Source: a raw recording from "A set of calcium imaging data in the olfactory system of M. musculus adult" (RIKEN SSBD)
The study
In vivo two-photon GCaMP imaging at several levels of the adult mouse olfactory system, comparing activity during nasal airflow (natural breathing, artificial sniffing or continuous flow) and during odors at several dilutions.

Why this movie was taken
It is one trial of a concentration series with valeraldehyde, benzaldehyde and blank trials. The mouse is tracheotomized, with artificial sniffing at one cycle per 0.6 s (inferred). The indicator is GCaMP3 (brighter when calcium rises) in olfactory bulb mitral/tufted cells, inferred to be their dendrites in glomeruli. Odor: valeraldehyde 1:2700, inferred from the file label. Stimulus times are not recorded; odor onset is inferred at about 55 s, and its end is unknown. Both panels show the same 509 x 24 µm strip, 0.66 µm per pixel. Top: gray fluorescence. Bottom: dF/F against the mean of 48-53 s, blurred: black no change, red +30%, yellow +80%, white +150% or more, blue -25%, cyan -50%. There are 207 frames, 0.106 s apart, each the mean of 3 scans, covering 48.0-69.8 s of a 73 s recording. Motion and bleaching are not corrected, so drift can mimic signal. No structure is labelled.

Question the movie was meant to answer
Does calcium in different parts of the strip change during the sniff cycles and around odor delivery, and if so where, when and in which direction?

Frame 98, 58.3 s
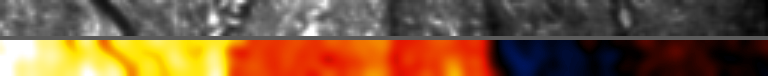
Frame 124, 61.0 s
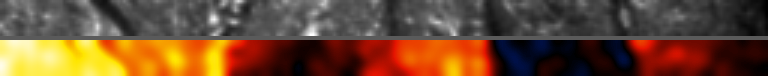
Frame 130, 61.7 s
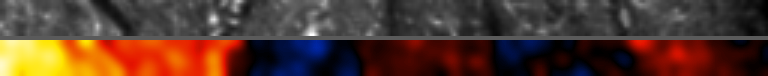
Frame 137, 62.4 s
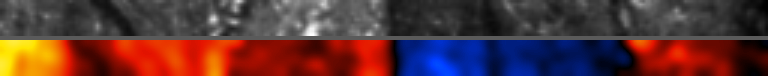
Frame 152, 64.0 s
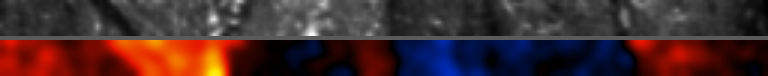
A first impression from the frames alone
Two-phase recruitment: brief early answer, silence, then a late sniff-locked rise that outlasts the odor. Seen: this tissue is almost rhythm-free before odor, rises to about 20% over the first two odor sniffs, fades by 57.2 s, then builds from about 59 s. It is strongest around 62.9-63.6 s, after delivery probably ended, and is still weakly raised at 69.8 s. The late rise waxes and wanes with the sniff (lower at 64.0, 65.0 and 66.2 s; higher at 64.7, 65.4 and 65.9 s). It concentrates in two fixed spots, one beside the oval body and one further out, and the first of these already stands out at 56.0-56.7 s. It opposes the lowered far territory next door and rises about a sample later. Inference: a delayed, focal excitation growing while most odor responses decay could be disinhibition, release from early feedforward inhibition, slow odor arrival, or recruitment of a few external tufted cells. An airflow response gained after odor is not explained by the background.

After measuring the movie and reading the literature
Delayed odor response that outlasts the odor
In all three valeraldehyde trials opened from one mouse, and in neither the blank nor the benzaldehyde trial, one patch of the brain's first smell-processing region answered briefly, nearly fell silent, then rose again while the odor was probably still on and kept pulsing with each sniff for about eight seconds after it ended, until the movie stops.

First the limits: one mouse, one domain, one trial per condition, and no recording of odor at the nose or of the sensory input. What happened is seen; why is not tested.

Glomeruli, where sensory axons meet mitral and tufted dendrites, can follow both nasal airflow and odor. The first reader saw the tissue beyond an oval body answer valeraldehyde twice. That holds. The domain rises 26%, falls to 5% at 57-58 s, climbs to 32% at 62-63.6 s and is still 23% up at the end. It does not drift, and the oval body beside it carries no rhythm.

Some details change. The second rise starts near 58.6 s, while steps elsewhere place odor from about 55.3 to 61.3-62 s. The two spots are the brightest parts of a domain that pulses as a whole. It opposes its neighbour only in sustained level.

The post-odor tail belongs to valeraldehyde. After odor, 13 of 13 sniffs exceed every pre-odor sniff in each of three valeraldehyde trials, against 0 of 13 in the blank and 1 of 13 with benzaldehyde. It grows with dose: 32, 77 and 92%. The part during odor is less telling at this weak dose. The blank rises by 23% at the switch and is 17% up at 59-60 s, close to the 26% and 18% here, though it lacks the trough and the continued climb.

Timing adds a clue. The post-odor rhythm peaks in the half-cycle opposite to the airflow rhythm of the two control trials in 39 of 39 sniffs over the three trials, whichever of three territories is the reference. So it does not look like the ordinary airflow response coming back. But in this trial 10 of 11 pre-odor sniffs were already faintly opposite, so odor need not have flipped them. Other territories also change phase, including the left edge after benzaldehyde, and most at the highest dose.

I favour continuing weak odor drive after an early decline, at about even odds. Release from inhibition may explain the delay: benzaldehyde suppresses this domain, yet no late excitation follows. An afterimage made by the circuit is possible. Against simple leftover odor, another territory switches off within about a sniff at the two weaker doses.

Averaging three scans per frame blurs peaks equally everywhere and cannot make a tail in three trials and none in two.

Facilitating, biphasic and slowly decaying responses are in print (PMC8059884). An odor afterimage is named in a paper I could not open, and the likely source paper was not readable. What is left is a repeatable sequence in one domain and its unusual sniff timing: a new case of a known kind.

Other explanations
- Release from early inhibition or disinhibition as cause of the delay (about 0.3, compatible with the above): for, benzaldehyde suppresses this domain to -13 to -15% and cuts its rhythm to 2% or less until odor end. Against as sole cause, no late excitation above +4% follows.
- Circuit-made afterimage without residual odor (about 0.2): not excluded; no test available.
- Return of an airflow response (about 0.1): for, the domain has a 12% rhythm in blank and 7% before benzaldehyde, but 1% before each valeraldehyde trial. Against, opposite phase in 39 of 39 post-valeraldehyde sniffs.
- Change of the sniff clock at odor end (about 0.05 for this trial): other territories shift by 48 degrees or less here, except the left edge (about 180), while the two controls' bright territory shifts by 8 or less. Less secure at 1:100.
- A few external tufted cells only (about 0.1): the rhythm is domain-wide, but the spots may be somata or tufts; cannot be told.
- Slow odor arrival (below 0.05): first answer within one sniff of onset, though this answer is no larger than the blank's, so arrival of odor itself is not proved by it.
- Motion, focus or bleaching (about 0.02): see drift measures. At 1:100 there is about 1 px of late drift.
- Bleed-through from the neighbour (about 0.02): the rhythm collapses at the dark border.
- Controls at a different depth (below 0.1): same spots recognisable, aligned at r 0.84-0.85.

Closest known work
NEAREST OPENED: PMC8059884 (passages). Glutamate onto mitral/tufted dendrites shows transient, slowly facilitating, biphasic and slowly decaying post-odor patterns that depend on glomerulus, odor and concentration; glutamate and calcium agree. Same kind of dynamics. LEFT AS NEW, as far as the passages read show: the sequence answer, near-silence, larger re-rise in one domain in 3 of 3 valeraldehyde trials, with a post-odor rhythm opposite in sniff phase to that domain's airflow rhythm in two other trials.
- Patterson, Lagier and Carleton 2013, PMC3761593 (could not be opened; title and citation only): odor representations persist as an afterimage. May already cover the persistence.
- PMC3578271 (opened; passages): juxtaglomerular OFF cells fire at odor offset. Differs: here the rise starts during odor.
- PMC3610170 (opened; passages): GCaMP2 in mitral/tufted cells; apparent offset responses follow sniff bursts. Differs: sniffing here is artificial and regular.
- PMC4672005 (opened; passages): adaptation and dilution similarly delay and weaken responses.
- PMC6397952 (opened; passages): cells sensitive to concentration decrements.
- PMC13116878 (abstract only): glomerulus-specific basal activity partly driven by airflow.
- PMC8127944, PMC6597857 (opened): nothing relevant matched.

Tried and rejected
- Motion or z-drift: rejected. The tracker did find about 1 px at 1:100.
- Focal two-spot origin: rejected, domain-wide.
- Sniff antiphase with the far territory: rejected, one-frame lag.
- Rise only after odor end: rejected.
- Return of the normal airflow rhythm: disfavoured by phase, with three references.
- 'Odor flips the phase' in this trial: withdrawn, since 10 of 11 pre-odor sniffs are already opposite.
- Clean half-cycle shift at 1:100: withdrawn, since other territories shift too.
- Phase uniqueness to this domain: withdrawn, left edge shifts after benzaldehyde.
- Processing: every frame averages 3 scans, giving about 5.6 samples per sniff, the same in all epochs and trials. This blurs peaks but cannot create a tail in 3 trials and none in 2 controls, nor an opposite phase. Blur and color scaling were bypassed with the gray panel. Black-level offset and 8-bit gray can distort percentages. One plane 24 um tall cannot exclude out-of-focus tissue. The excerpt ends at 69.8 s, so the tail's end is unseen. Changing the assumed frequency by 0.005 Hz moves the phases by about 18-30 degrees but leaves the difference at 121 degrees or more in valeraldehyde and 37 or less in controls.
- Unresolved: why the airflow rhythm is weak before all three valeraldehyde trials (trial order, earlier odor or depth).

